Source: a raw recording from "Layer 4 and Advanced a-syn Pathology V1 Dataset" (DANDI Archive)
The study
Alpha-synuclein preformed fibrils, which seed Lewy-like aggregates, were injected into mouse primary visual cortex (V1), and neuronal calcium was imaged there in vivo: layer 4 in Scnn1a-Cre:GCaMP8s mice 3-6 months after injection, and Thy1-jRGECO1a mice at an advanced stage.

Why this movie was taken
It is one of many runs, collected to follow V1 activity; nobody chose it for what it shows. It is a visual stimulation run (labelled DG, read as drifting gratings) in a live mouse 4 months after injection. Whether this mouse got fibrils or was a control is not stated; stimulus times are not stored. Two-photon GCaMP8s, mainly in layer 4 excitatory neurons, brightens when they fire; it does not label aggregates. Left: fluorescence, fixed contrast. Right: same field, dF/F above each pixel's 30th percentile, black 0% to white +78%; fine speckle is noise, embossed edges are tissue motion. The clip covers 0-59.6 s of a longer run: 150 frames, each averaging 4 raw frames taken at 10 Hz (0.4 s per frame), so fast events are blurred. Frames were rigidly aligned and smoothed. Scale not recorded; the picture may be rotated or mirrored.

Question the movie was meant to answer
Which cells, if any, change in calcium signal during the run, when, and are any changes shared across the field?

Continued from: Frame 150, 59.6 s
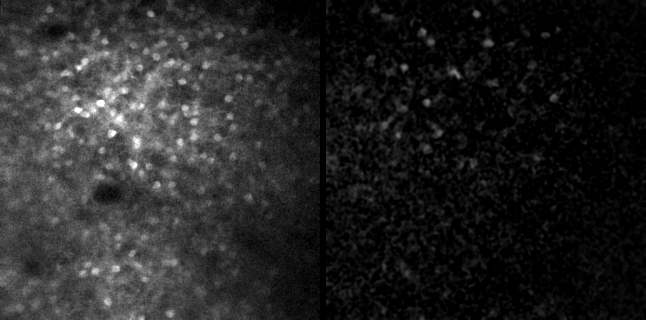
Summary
Layer 4 excitatory neurons of mouse V1 receive thalamic input, amplify it through recurrent connections and are restrained by inhibition. GCaMP8s reports the calcium that enters when they spike. Throughout the minute, small, changing sets of neurons fired while most somata stayed near neuropil level. One neuron at the edge of the dense group was active for most of 2.0-11.6 s; a steep shared rise at 7.6 s added a few others that stayed high until 10.4 s. At 12.4-13.6 s about ten others, largely a new set, fired with a regional neuropil rise and mostly faded by 14.4 s. After a lull, many of the same cells fired again from 24.4 s. One neuron went off-scale at 34.8-35.6 s, then held a low plateau until about 39 s. A dense-group neuron fired intermittently from about 40 s and at or near the display limit from 49.2 to about 56 s, while cells seen earlier rejoined at 52.8-56.4 s. Shared neuropil rises and lows recurred throughout. They are probably mainly real, because silent somata kept most of their contrast through them, with movement or focus adding at moments such as 30.0 and 48.4 s.

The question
The movie answers this partly. It shows clearly that some neurons change, and when: the edge neuron (2.0-11.6 s), the vessel-side cell (12.4-15.2 s), the distant cell's neighbour (13.6-16.4 s), the neuron beyond the vessel-like gap (34.8-36.0 s), the persistent dense-group neuron (49.2-56 s) and the outer margin cell (52.8-56 s) are the strongest cases. Their bouts are staggered and usually outlast the shared swings. Changes are also shared across the field, with rises at 7.6, 23.6 and 58.8 s and lows at 17.6, 28.8, 32.4, 36.4, 40.8, 48.4 and 57.6 s. In the second half the swings follow a cycle of about 4 s. Most other grating runs examined, including one from this mouse, show the same period, while a spontaneous run from this mouse has swings as large but no such rhythm. This points to a stimulus-timed part on top of ongoing activity. In layer 2/3 of mouse V1, neuropil responds to gratings more reliably than cells and fluctuates coherently over at least 200 µm (PMC5519560). Stimulus times are still needed to say which changes the gratings caused, and nothing can be said about aggregates.

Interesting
Some neurons keep firing for seconds while adjacent cells stay silent, most clearly the persistent neuron. This could reflect sharp tuning in V1's intermixed layout, spontaneous bursting or hyperexcitability; raised spontaneous activity was reported in somatosensory cortex nine months after fibril seeding (PMC8643497). I am fairly sure of the bouts, but not of the cause. Aligning repeated trials to grating direction, and comparing fibril-injected mice with controls, would separate these.

Active sets recur. Ten of the fifteen cells most active at 24.4-25.2 s had fired at 12.4-13.6 s, three times the chance number, and the pairs seen at 13.2 s and at 7.6-10.4 s return at 52.8 and 54.8 s. A repeated grating direction or a recurring spontaneous ensemble could do this; confidence is good for the first match and modest for the later ones. The stimulus log, or the same cells followed in darkness, would decide.

Thin processes lit up beside strongly active somata at 12.4-13.2, 34.8 and 54.8 s and faded before the soma. They are probably dendrites invaded by spikes and clearing calcium faster, though axons or focus shifts are possible; confidence is moderate. Faster, higher-magnification imaging of sparsely labelled neurons, with z-stacks to trace each process, would test this.

